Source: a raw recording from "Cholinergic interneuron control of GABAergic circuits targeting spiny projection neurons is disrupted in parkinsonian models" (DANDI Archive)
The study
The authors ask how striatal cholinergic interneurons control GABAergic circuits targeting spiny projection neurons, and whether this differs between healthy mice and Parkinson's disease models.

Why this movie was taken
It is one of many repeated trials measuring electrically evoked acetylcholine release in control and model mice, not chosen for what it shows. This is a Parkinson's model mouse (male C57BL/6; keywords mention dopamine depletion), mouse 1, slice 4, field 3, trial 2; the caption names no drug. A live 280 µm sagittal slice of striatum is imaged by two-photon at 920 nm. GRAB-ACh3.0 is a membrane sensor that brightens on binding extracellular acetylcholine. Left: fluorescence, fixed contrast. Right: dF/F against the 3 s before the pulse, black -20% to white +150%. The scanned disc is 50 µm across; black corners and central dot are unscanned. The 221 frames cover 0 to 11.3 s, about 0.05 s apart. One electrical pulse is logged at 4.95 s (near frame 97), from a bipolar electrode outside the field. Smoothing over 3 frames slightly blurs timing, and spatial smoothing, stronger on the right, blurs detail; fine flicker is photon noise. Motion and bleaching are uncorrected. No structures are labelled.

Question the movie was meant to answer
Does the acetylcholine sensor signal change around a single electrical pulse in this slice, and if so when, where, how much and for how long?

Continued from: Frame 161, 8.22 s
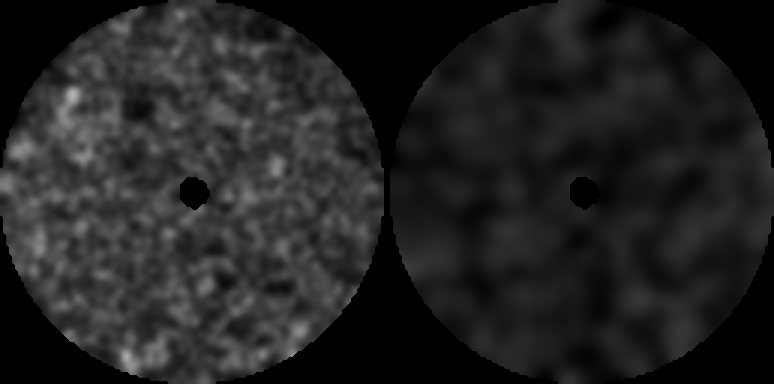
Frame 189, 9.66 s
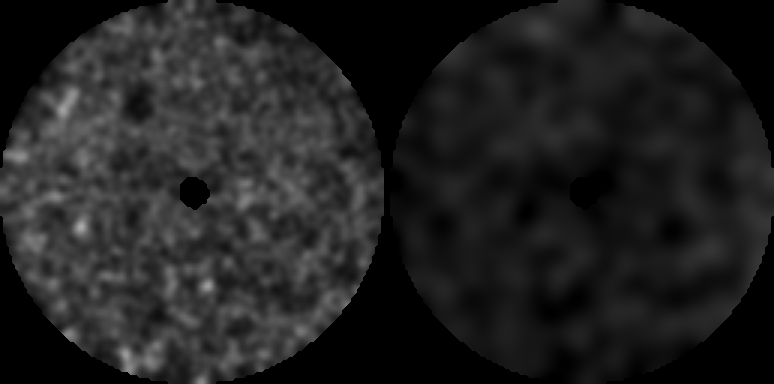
The neuropil remains at rest from about 3.3 to 4.7 s after the pulse, with no sign of acetylcholine release. GRAB-ACh3.0 dF/F averages about 3-5% below zero across the disc, and the cholinergic axons show no further shared discharge in the sampled frames. The post-pulse quiet now lasts about as long as the quiet before it, so the evoked release left no detectable change in spontaneous synchronous activity, although one trial is a short test.

Small dark spots, including those beside the unscanned centre, move or vanish within a quarter of a second, so they are noise rather than local losses of acetylcholine. The offset below baseline deepens slightly further, from about 3% to 4-5%. A slow loss that began before the pulse and still continues favours mild bleaching over a cholinergic pause, but the sensor signal alone cannot exclude a lasting small fall in tonic release. The dim gap keeps its place, so large tissue movement is unlikely to explain the offset.

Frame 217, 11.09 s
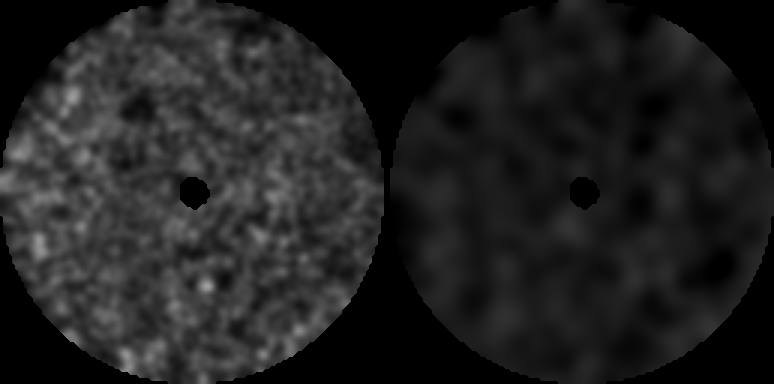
The neuropil remains at rest: its acetylcholine level did not visibly change from about 4.7 to 6.1 s after the pulse. GRAB-ACh3.0 dF/F has levelled off at about 4-5% below zero, and its weak bright and dark patches move or vanish between samples, so neither local release nor local loss is supported. The offset shows no recovery, and its slow course from the start of the recording leaves mild bleaching as its likeliest cause. The dim gap keeps its place.

So far in the trial, one pulse was followed by one broad release, probably from many cholinergic axons. Sensor signal peaked near 5.0 s at roughly 80-90% dF/F, decayed with a time constant near 0.2 s, was about 4% above baseline by 0.7 s and lost that small remainder over the next second. Free acetylcholine probably cleared sooner. These axons can therefore still release acetylcholine in this model mouse, but only comparison with control slices could show whether dopamine loss altered its amount or clearance.

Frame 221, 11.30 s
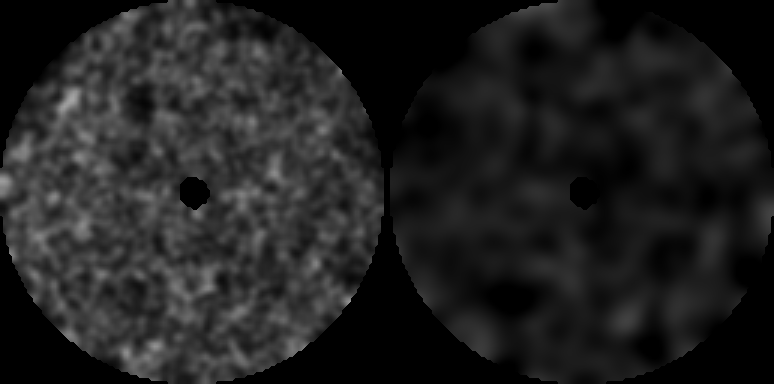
The neuropil is still at rest in the last 0.2 s, and its acetylcholine level did not visibly change. GRAB-ACh3.0 dF/F stays about 4-5% below zero across the disc, so the cholinergic axons show no second shared discharge up to about 6.3 s after the pulse, when the recording ends.

A faint curved band near the centre at 11.20-11.25 s has largely broken up by 11.30 s, and a small patch farther out brightens only in the last two frames. Both are about as weak as the usual flicker, and frame averaging can make noise last this long, so neither is good evidence of local release. The final frame looks slightly patchier, perhaps because fewer frames are available to average at the end of the recording. The dim gap holds its place, and the negative offset shows no recovery, as expected of bleaching, although a small lasting fall in tonic acetylcholine cannot be ruled out.

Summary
Striatal cholinergic interneurons supply the neuropil through dense, overlapping axons, and acetylcholinesterase normally clears their transmitter rapidly near release sites. GRAB-ACh3.0 reports acetylcholine bound at sensor-bearing membranes, so its signal can outlast free transmitter. For about 4.8 s the unstimulated neuropil showed no detectable shared discharge, only a slow decline of about 5%, probably bleaching; scattered tonic firing could be hidden.

Around the 4.95 s pulse, many cholinergic axons probably released together. Sensor signal appeared at 4.88 s in the inner disc and reached the whole disc by 4.98 s. The centre led the rim by one frame in both rise and fall, as an inward spiral scan would produce, so this is not evidence that acetylcholine spread outward. Signal peaked near 5.0 s, then decayed with a time constant near 0.2 s, a pace that sensor unbinding and transmitter clearance could both shape. It was about 4% above baseline by 5.65 s. No second discharge followed up to 11.30 s.

The slice also shifted by about 0.65 µm at the pulse and eased back over the next two seconds. This distorted dF/F beside a dim gap, but does not explain the broad rise: at 5.65 s more than half the shift remained while about 95% of the signal had gone.

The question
Yes: acetylcholine sensor signal rises around the single pulse, and this movie answers that clearly for this field and trial. The rise shows from 4.88 to 4.98 s; its apparent start before 4.95 s fits three-frame averaging, and the edge of the first responding area fits an inward scan interrupted at about 4.95 s, but exact latency is unresolved. It covers the whole 50 µm disc, unevenly, and peaks at roughly 80-90% dF/F at 4.98-5.03 s (disc average about 83%). It falls to about 35-50% by 5.14 s, 16% by 5.34 s and 4% by 5.65 s, so most of it lasts about 0.7 s; 2-4% lingers until about 6.3 s. How long free acetylcholine lasted is answered only partly. Whether dopamine loss altered release needs many matched control slices: among the single trials compared, model-mouse fields peaked from about 76 to 135% and one control field at about 10%, with stimulus and sensor level not known to match. The cholinergic source needs a drug or genetic test.

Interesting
1. One side of the disc responded more strongly (about 60% against 42% at 5.14 s) but decayed at a similar pace, and its lead survives when the tissue shift is allowed for. Denser terminals or better sensor contrast could explain this. Confidence is moderate for the difference, low for its cause. Repeat trials, moving the electrode, saturating the sensor with agonist and staining cholinergic axons afterwards would test it. The brightest spot, beside the dim gap, was mostly movement.

2. The main decay showed no second peak, suggesting one brief release. Confidence is moderate, because slow unbinding could hide continuing release and the 2-4% tail could be either release or settling tissue. The same sensor decayed over about 0.2 s in another field of this slice but about 0.3 s in two other model-mouse fields, so sensor unbinding alone may not set the pace. In other mouse striatal slices acetylcholinesterase inhibition lengthened the sensor's decay [PMC13449880]; repeating that here, and paired pulses with and without a muscarinic antagonist that spares the sensor, could separate clearance from autoreceptor control.

3. No brief dip followed, but dF/F slid from about 1% below zero at 6.7 s to 4-5% below by 9.5 s. Because a similar decline was already under way before the pulse, bleaching is likeliest; a lasting fall in tonic release is possible. Confidence in a biological cause is low. Unstimulated trials, a muscarinic antagonist that blocks the sensor, and recordings from interneurons would separate these.

